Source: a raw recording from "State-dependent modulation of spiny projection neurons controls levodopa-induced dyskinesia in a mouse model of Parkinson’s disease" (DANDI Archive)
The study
The authors ask how parkinsonism (6-OHDA lesion) and levodopa-induced dyskinesia change striatal acetylcholine release and its control by dopamine D2 receptors, comparing slices from unlesioned, lesioned and levodopa-treated mice.

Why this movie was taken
It is one of many, here from an unlesioned wild-type male. Two-photon imaging of an acute dorsolateral striatum slice; virally expressed GRAB-ACh3.0 brightens with extracellular acetylcholine. Columns are separate trials at one site, in order: no drug, 10 µM quinpirole (D2 agonist; 32 min after column 1), 10 µM sulpiride (D2 antagonist; 54 min). Washout is not stated and the field can shift. Top: lightly smoothed fluorescence. Bottom: dF/F against each trial's own pre-stimulus mean, heavily smoothed, black -10% to white +43%. Contrast is shared across columns. In every panel 20 pulses (20 Hz, 0.3 mA) run from 4.9 to 5.9 s, from an electrode about 200 µm away, out of view. 75 frames, 0 to 14.77 s, about 0.2 s each; line scanning can make a straight band in the first frame after stimulus onset. Displayed pixels 0.173 µm; panels about 50 µm wide. Single plane; no motion, bleaching or detector background correction. The dark area is not identified.

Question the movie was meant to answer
Does sensor brightness change around the stimulation, when and where, and does this differ between baths?

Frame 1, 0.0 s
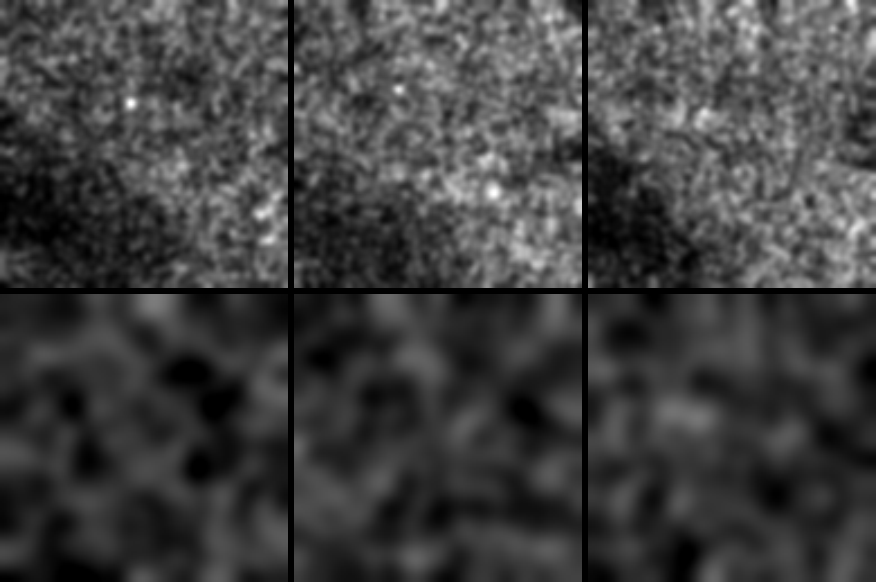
The tissue is dorsolateral striatal neuropil, a dense felt of axons and dendrites. Virally infected cells carry GRAB-ACh3.0, a muscarinic receptor-based sensor, on their membranes, and the fine, unresolved speckle in all three trials fits sensor spread through such processes. The dim region low on one side recurs with a changed outline, so nearly the same site is probably in view; it holds little sensor signal and could be a soma, vessel or fibre bundle.

From other work, striatal acetylcholine comes mainly from sparse, spontaneously active cholinergic interneurons with huge axonal arbors, and acetylcholinesterase clears it quickly. Dopamine acting on their D2 receptors slows firing and reduces release. The coming pulse train should excite cholinergic axons, and also dopamine axons, whose release could restrain acetylcholine during the train. Quinpirole should mimic that brake and sulpiride lift it, if the brake is active in this unlesioned slice.

Now the slice is unstimulated. Sensor fluorescence sits near each trial's own baseline, with small patches above and below it that look like photon noise after smoothing rather than local release. Tonic acetylcholine may be present, but normalising each trial to itself hides any difference in resting level between baths.

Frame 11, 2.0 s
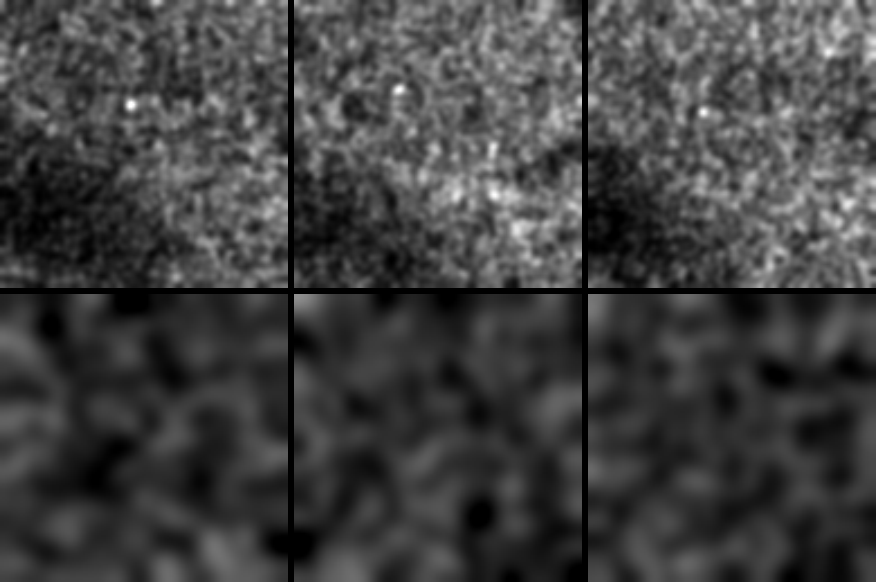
The slice is still resting: none of the three trials shows a sustained rise or fall in sensor fluorescence, so extracellular acetylcholine is not changing lastingly across this neuropil before the pulses.

Brief brightenings do occur. A patch at the edge of the sulpiride field at 0.6 s is local, but at 1.4 s the drug-free neuropil brightens by about 3% on average, well above its usual frame-to-frame scatter, with its clearest patches in and beside the dim region. It is gone by 1.6 s. In other preparations GRAB-ACh3.0 takes several hundred milliseconds or more to dim after acetylcholine is removed, so a real release event should outlast one 0.2 s frame. A momentary focal or brightness change is more likely, and few photons in the dim region inflate dF/F there.

A bright punctum stays put within each trial, fainter under sulpiride. Its fixed place argues against release; it is probably clustered sensor or autofluorescent material.

The cholinergic interneurons may still be firing tonically. Steady release balanced by cholinesterase would look equally flat here.

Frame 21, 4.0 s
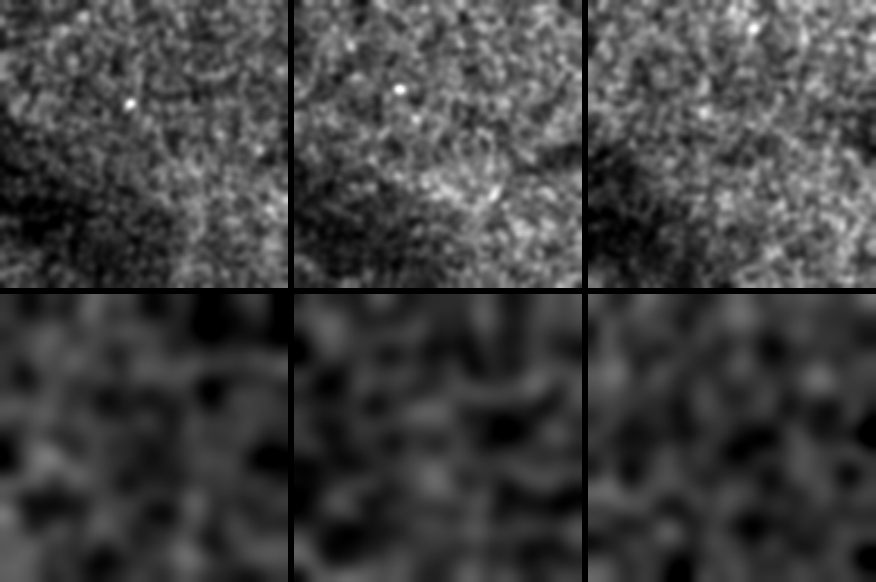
The neuropil remains at rest in all three trials, with less than a second to go before the pulses. Sensor fluorescence shows no sustained or field-wide change, so any acetylcholine that the interneurons release tonically is either being cleared at a matching rate or staying below what this single plane can resolve. The clearest local rises, both at 3.0 s along the edges of the drug-free and sulpiride fields, have gone from the dF/F by 3.4 s. They are no larger than the usual flicker, so they are weak evidence for spontaneous release.

The sulpiride trial shows the same neuropil as the drug-free trial, displaced by about 3 µm: its fine texture and its fainter punctum shift together. The quinpirole trial matches the drug-free texture only weakly, and its punctum does not sit where that match would put it, so it probably images a slightly different depth. A comparison of drug-free with sulpiride therefore samples nearly the same processes, whereas one with quinpirole may not.

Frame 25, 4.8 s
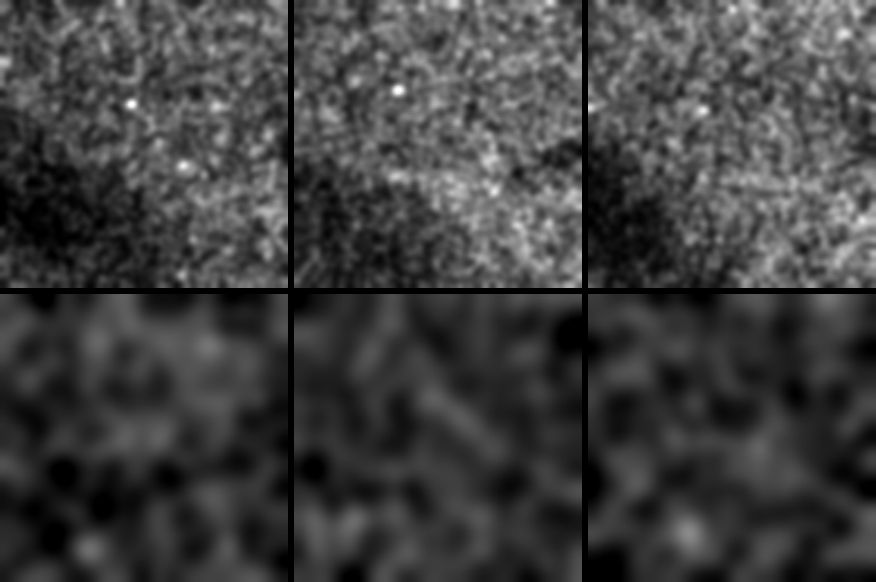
The neuropil is still at rest in all three trials as the pulses are about to begin, with no sustained change in acetylcholine signal. The strongest candidate for spontaneous release so far comes in the drug-free trial at 4.6 s, when GRAB-ACh3.0 brightens by about 3% over the field and 4 to 5% in its sensor-rich part, most in two neighbouring patches. It precedes the pulses, so they did not evoke it. By 4.8 s the field is back at baseline. A brief burst from a cholinergic axon is possible, but such fast fading is hard to square with the sensor's slow unbinding, so a momentary focal or brightness change remains at least as likely. The drug-free trial is the noisiest of the three before stimulation, which matters for judging its small later changes.

In the quinpirole trial the punctum nearly disappears at 4.4 s and is back by 4.6 s, so single-frame changes in bright structures say little about release.

These levels are the reference for judging evoked release, which should outlast a single frame and spread more widely.

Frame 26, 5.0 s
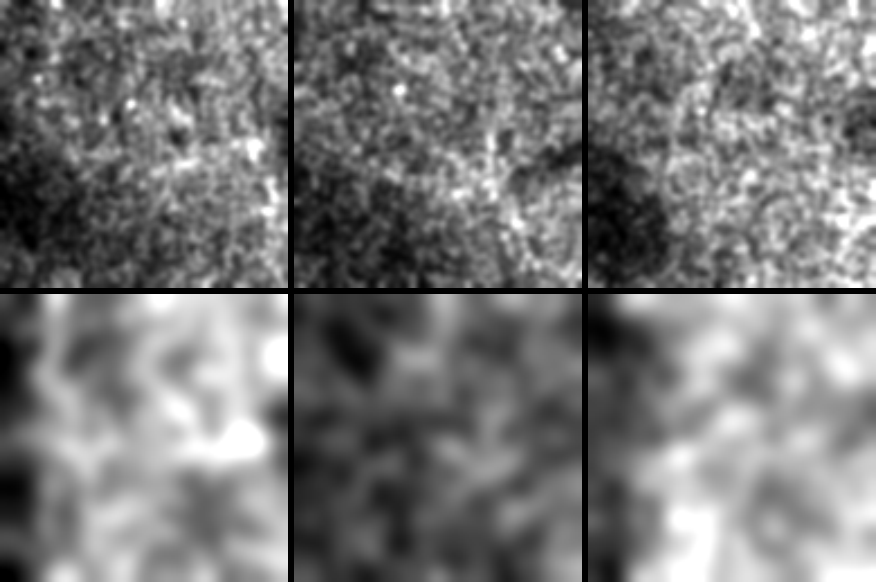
The first pulses have triggered acetylcholine release: GRAB-ACh3.0 brightens across most of the drug-free and sulpiride fields within one frame, far beyond the earlier flicker. Such a fast, widespread rise fits near-synchronous release from many varicosities of the dense cholinergic arbor. The unresponsive strip along one edge was probably scanned before the first pulse, so it does not show a travelling wave of release.

With quinpirole, the neuropil responds only weakly, with modest rises near a process beside the dark cleft. D2 activation on cholinergic axons, already under way before the train, probably lowers release from the first pulse by reducing calcium entry or axonal excitability. The strong response in the later sulpiride trial argues against simple rundown.

Sulpiride does not yet clearly exceed drug-free. That is expected if dopamine released by these pulses has had too little time to engage D2 receptors. The patchiness may reflect local release, but noise contributes too.

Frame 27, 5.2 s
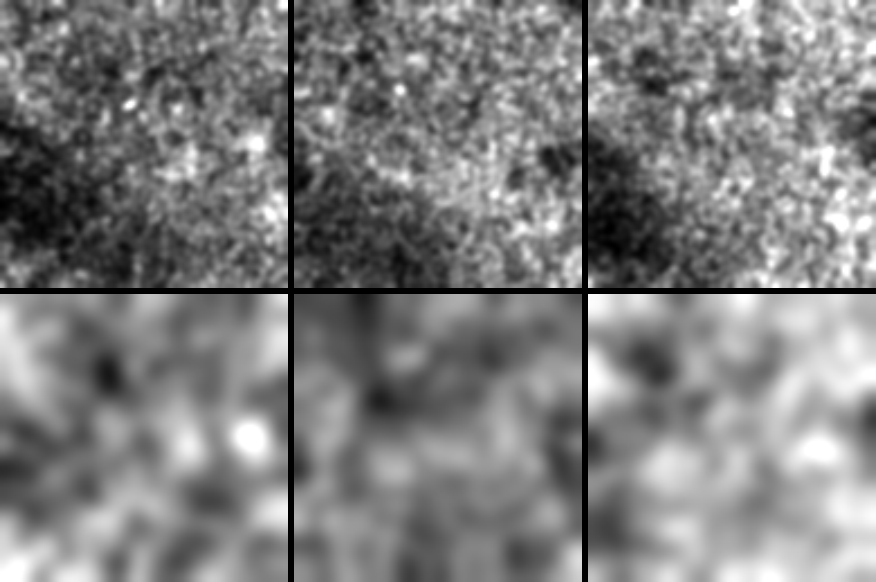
With the pulses continuing, the three trials diverge. In the drug-free neuropil, GRAB-ACh3.0 dims across much of the field, from about 26% to 19% above baseline away from the late-scanned edge, keeping a hot spot where the earlier response was strong. With sulpiride the signal holds near 28% there and now clearly exceeds drug-free.

Dopamine released early in the train may already be acting on D2 receptors to cut acetylcholine release per pulse, with sulpiride blocking this brake. Vesicle depletion or muscarinic autoreceptors could add to the drug-free decline. The tissue has moved sideways by only a fraction of a micrometre, too little to dim the whole field, and another unlesioned slice recorded the same way loses its drug-free signal just as early, so this looks like biology more than noise.

With quinpirole, the signal doubles to about 14%, narrowing the gap with drug-free, although it is still the weakest. D2 activation therefore reduces and slows the response without abolishing it, with small amounts building up over the first pulses.

The previously unresponsive edge strip has brightened fully in the drug-free trial and largely with sulpiride, supporting scan timing as its cause.

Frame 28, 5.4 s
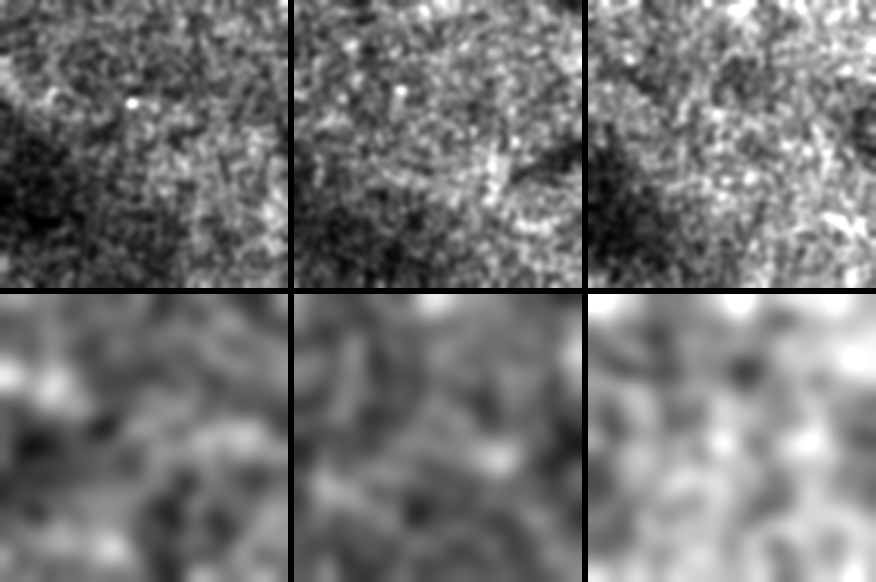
With the train about half done, acetylcholine signalling has halved in the drug-free neuropil but remains strong with sulpiride. GRAB-ACh3.0 dims a second time in the drug-free trial, to about 13%, still clearly above baseline and only just above quinpirole's 11%, so this is a continuing decline rather than a one-frame noise dip. Under sulpiride it stays near 25% across most of the field.

Because these two trials began similarly, a D2 brake recruited by dopamine during the train is a good explanation. Vesicle depletion or muscarinic feedback should also act under sulpiride, so neither alone readily explains the split, though these are single trials.

With quinpirole, the mean response has slipped back from its higher level at 5.2 s, so the build-up over pulses has already ended; the terminals release little per pulse and clearance now matches or exceeds it. The brighter spot beside the cleft may partly reflect movement, since the cleft's outline also changes. The drug-free hot spot has weakened and other patches have appeared, so a patch in any one frame is a poor guide to where release occurs.

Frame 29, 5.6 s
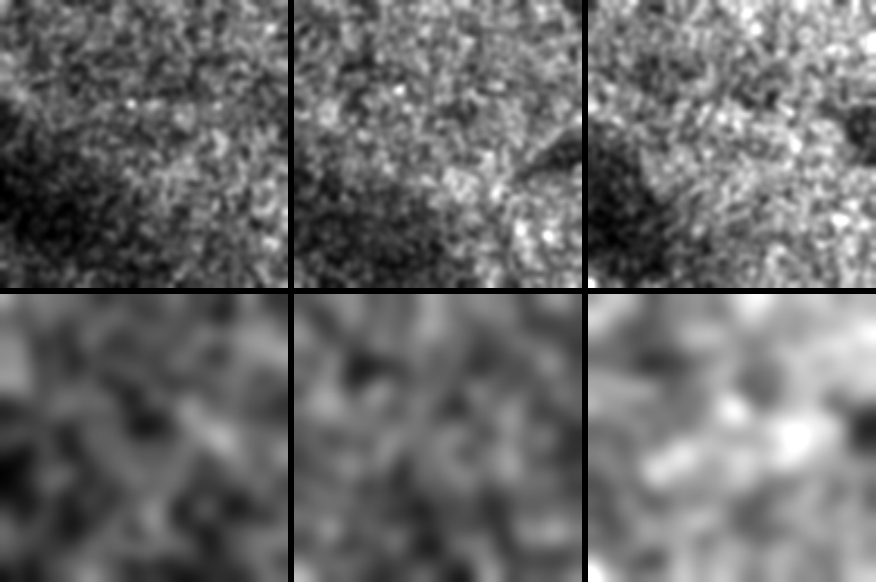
Acetylcholine signalling keeps weakening in the drug-free neuropil although the pulses continue, while under sulpiride it stays high. Drug-free GRAB-ACh3.0 is now about 7% above baseline, below quinpirole's 10%; another unlesioned slice shows the same crossing. Dopamine released during the train probably drives much of this fall through D2 receptors: in lesioned slices recorded the same way, where dopamine is depleted, no-drug and sulpiride responses run close together through the train. But if D2 activation alone set the level, drug-free should settle at quinpirole's level, not under it. Its large early release may also deplete vesicles or engage muscarinic autoreceptors more than quinpirole's small release does. The field has moved too little to account for the fall.

With sulpiride, the neuropil averages about 22%, slightly down, and is strongest in a central band. Terminals there can evidently sustain release for most of the train. The dark local loss beside the notch at its edge is more likely displacement than an acetylcholine fall.

Quinpirole's response stays modest. Its bright spot beside the cleft has faded, favouring movement or noise over a persistent release site.

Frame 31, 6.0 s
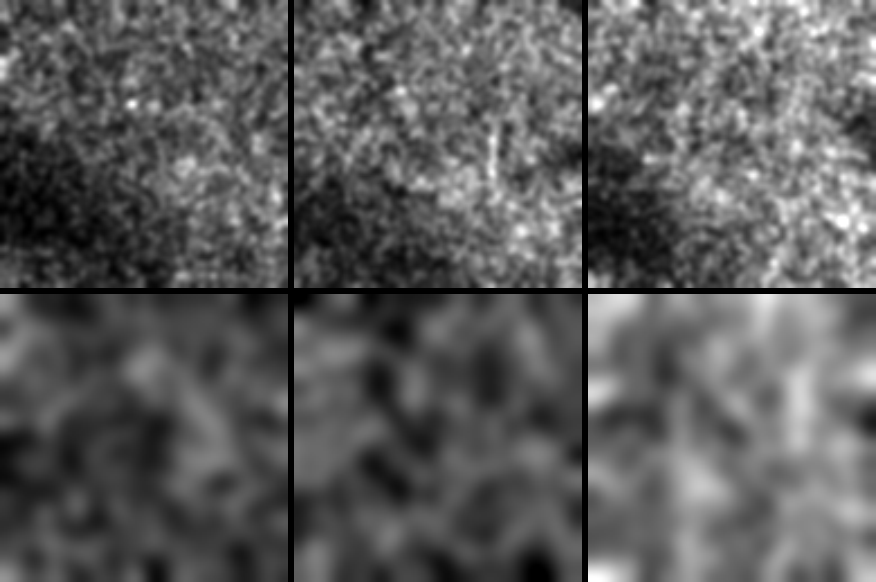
The pulses end in this interval, and acetylcholine signalling under sulpiride begins to subside in earnest. GRAB-ACh3.0 has already slipped from its mid-train level to about 19% at 5.8 s, so release sags a little even with D2 receptors blocked, and it is about 16% at 6.0 s, well above baseline. Once release stops, cholinesterase should clear acetylcholine quickly, so the remaining glow probably reflects slow sensor unbinding as well as any transmitter still present.

In the drug-free and quinpirole neuropil, the signal is already low, about 4 and 5% by 6.0 s, and settles slightly further toward baseline, with no visible rebound at train end. If dopamine is the brake, it need not lift at once, because D2 signalling through G proteins should outlast the pulses.

Under sulpiride, an elongated patch at 5.8 s persists at 6.0 s. It lies where the response was strong throughout the train, in the same piece of neuropil as the drug-free hot spot, so this spot probably has denser release or more responsive sensor. With quinpirole, a thin bright streak appears as the neighbouring cleft shrinks, so a process drifting into focus or a motion artefact is likelier than release.

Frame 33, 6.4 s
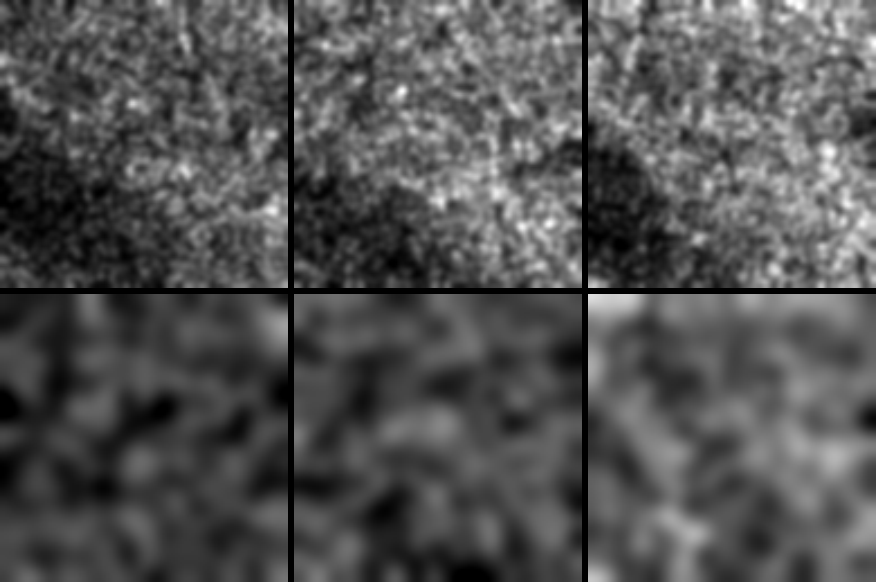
With the train over for about half a second, acetylcholine signalling under sulpiride is subsiding gradually. GRAB-ACh3.0 drops to about 14% at 6.2 s and 11% by 6.4 s, so most of that neuropil stays clearly above baseline. Meanwhile the drug-free trial is within about 2% of baseline and quinpirole about 4% above it, with no delayed rise in either.

This tail sharpens the reading of the drug-free trial. There, the signal fell faster while pulses continued than it now falls under sulpiride without pulses. Since the sensor is the same, drug-free release must have been nearly shut off after the first few pulses, while acetylcholine persists longer under sulpiride, perhaps because more was released or because interneurons keep firing. Another unlesioned slice gives the same fast drug-free fall, so noise and movement are unlikely to have created it. The small drift of the sulpiride field, about half a micrometre, mainly affects edges.

The elongated sulpiride patch persists at 6.2 s and loses its outline by 6.4 s, although that spot stays brighter than the field average. A new streak follows the dark region's shifting border, so movement is likelier than localised release.

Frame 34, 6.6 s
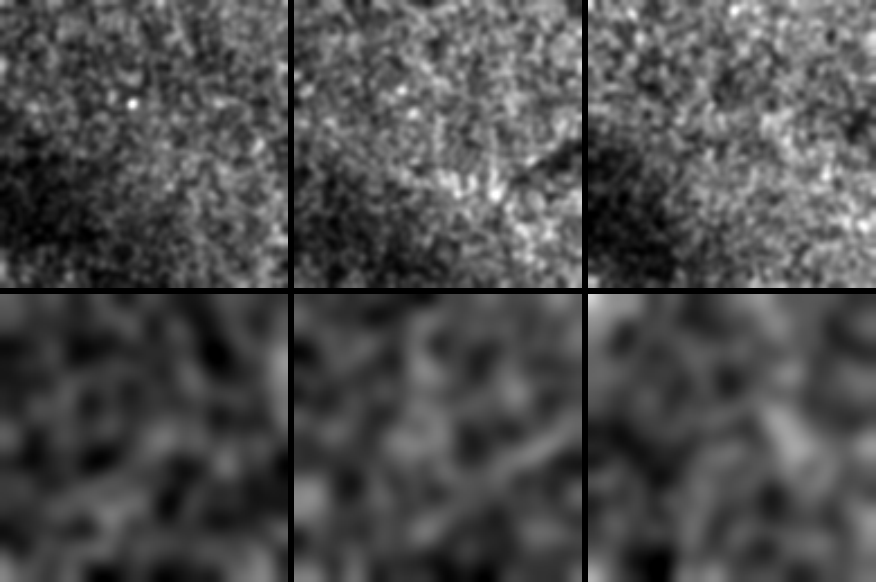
The acetylcholine signal under sulpiride continues to fall: about 0.7 s after the last pulse, GRAB-ACh3.0 dims across most of that neuropil from about 11% to 6% in one frame, leaving it only modestly above baseline. With evoked release over, cholinesterase has probably removed most of the transmitter, and the remaining glow could be sensor still unbinding. This is the largest single step in an otherwise steady decline, so it could include some noise or a slight focal change.

The streak along the dim region's border has turned dark, as a shifting edge would make it. A brighter elongated patch overlaps the spot that has responded most strongly since the train, so it is probably lingering acetylcholine signal rather than a new release.

The drug-free neuropil is at its lowest since the pulses, about 1% above baseline, and quinpirole is about 4% above. The more strongly the drug-free terminals responded at first, the more completely they seem to have been silenced. Quinpirole's diagonal streak lies along the cleft, whose outline has sharpened, so movement is likelier than renewed release.

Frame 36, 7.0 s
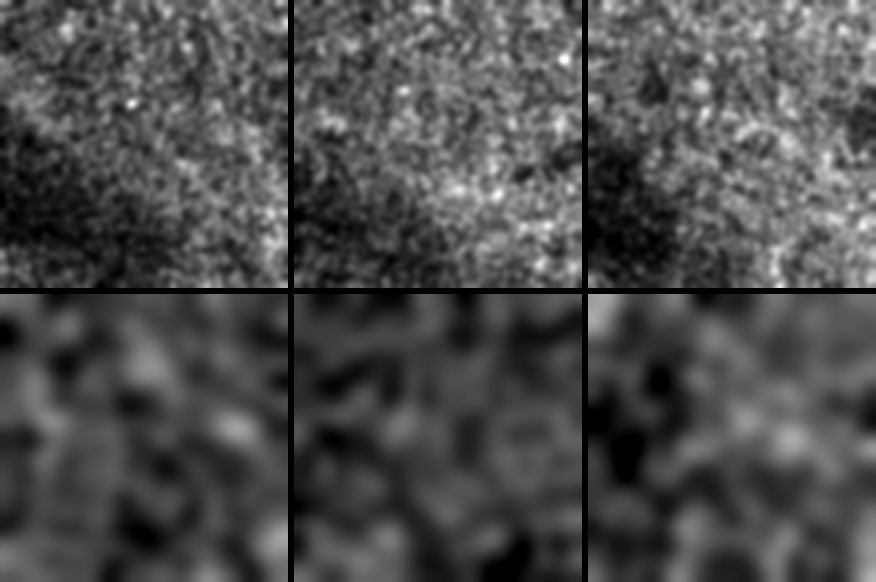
Acetylcholine signalling under sulpiride has not finished subsiding: about a second after the train, GRAB-ACh3.0 is level at about 6% at 6.8 s and 5% at 7.0 s in the field mean, higher in the sensor-rich neuropil. The decay has slowed, as expected when little transmitter is left and the sensor unbinds, although residual transmitter or continuing interneuron firing could also sustain the tail. The dark patches beside the dim region at 7.0 s are local and sit where few photons make dF/F unstable, so they are poor evidence for acetylcholine loss.

The drug-free neuropil has brightened again, from about 1% at 6.6 s to 4% in both of these frames. The patches differ between the two, but the field average holds, which single-frame flicker would not. A small delayed rise in acetylcholine is therefore possible as interneurons resume or rebound after suppression, though slow focal change could look similar. With quinpirole, the signal settles to about 2%. Its diagonal streak is gone by 6.8 s, when the cleft darkens at the field's edge, further supporting movement.

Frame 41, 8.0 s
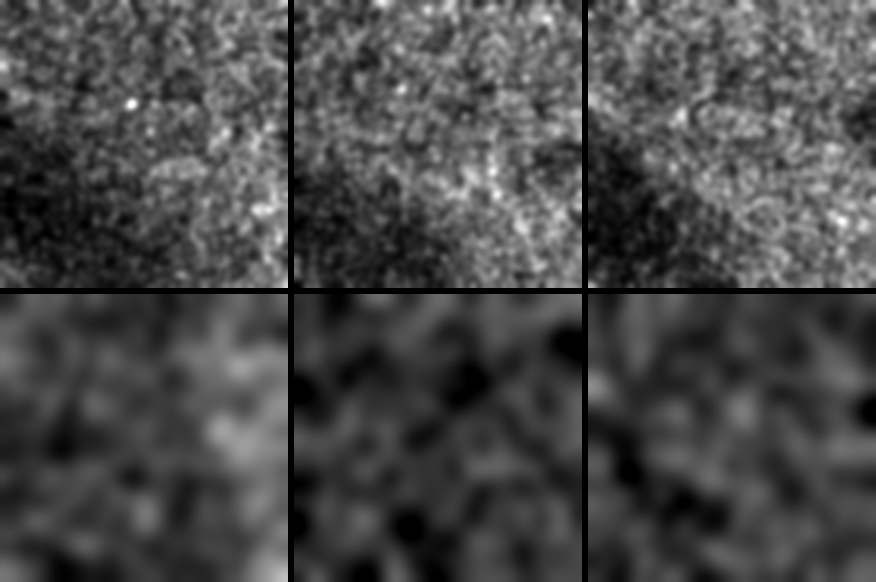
The evoked acetylcholine signal under sulpiride has largely subsided about two seconds after the train. GRAB-ACh3.0 stays modestly raised over the sensor-rich neuropil at 7.2 and 7.4 s, then averages about 2% by 7.8 to 8.0 s. This supports a gradual decay, as expected when cholinesterase clears transmitter and the sensor then unbinds, although residual release cannot be excluded. The dark patches along the dim region's border fit tissue shift better than acetylcholine loss.

The drug-free neuropil is now at least as bright as sulpiride, and from 7.6 s brighter than both other trials, holding at about 3 to 6% in every frame after its low at 6.6 s. Brightest patches move from frame to frame, but on average the rise lies on the side away from the dim region and is strongest where the evoked response was strongest, here and in the matching spot of the sulpiride trial. That favours a small renewed rise in acetylcholine, perhaps rebound firing of interneurons after suppression. Focal drift could still contribute, since bright structures at that edge also vary.

Quinpirole stays near baseline, with no comparable late rise.

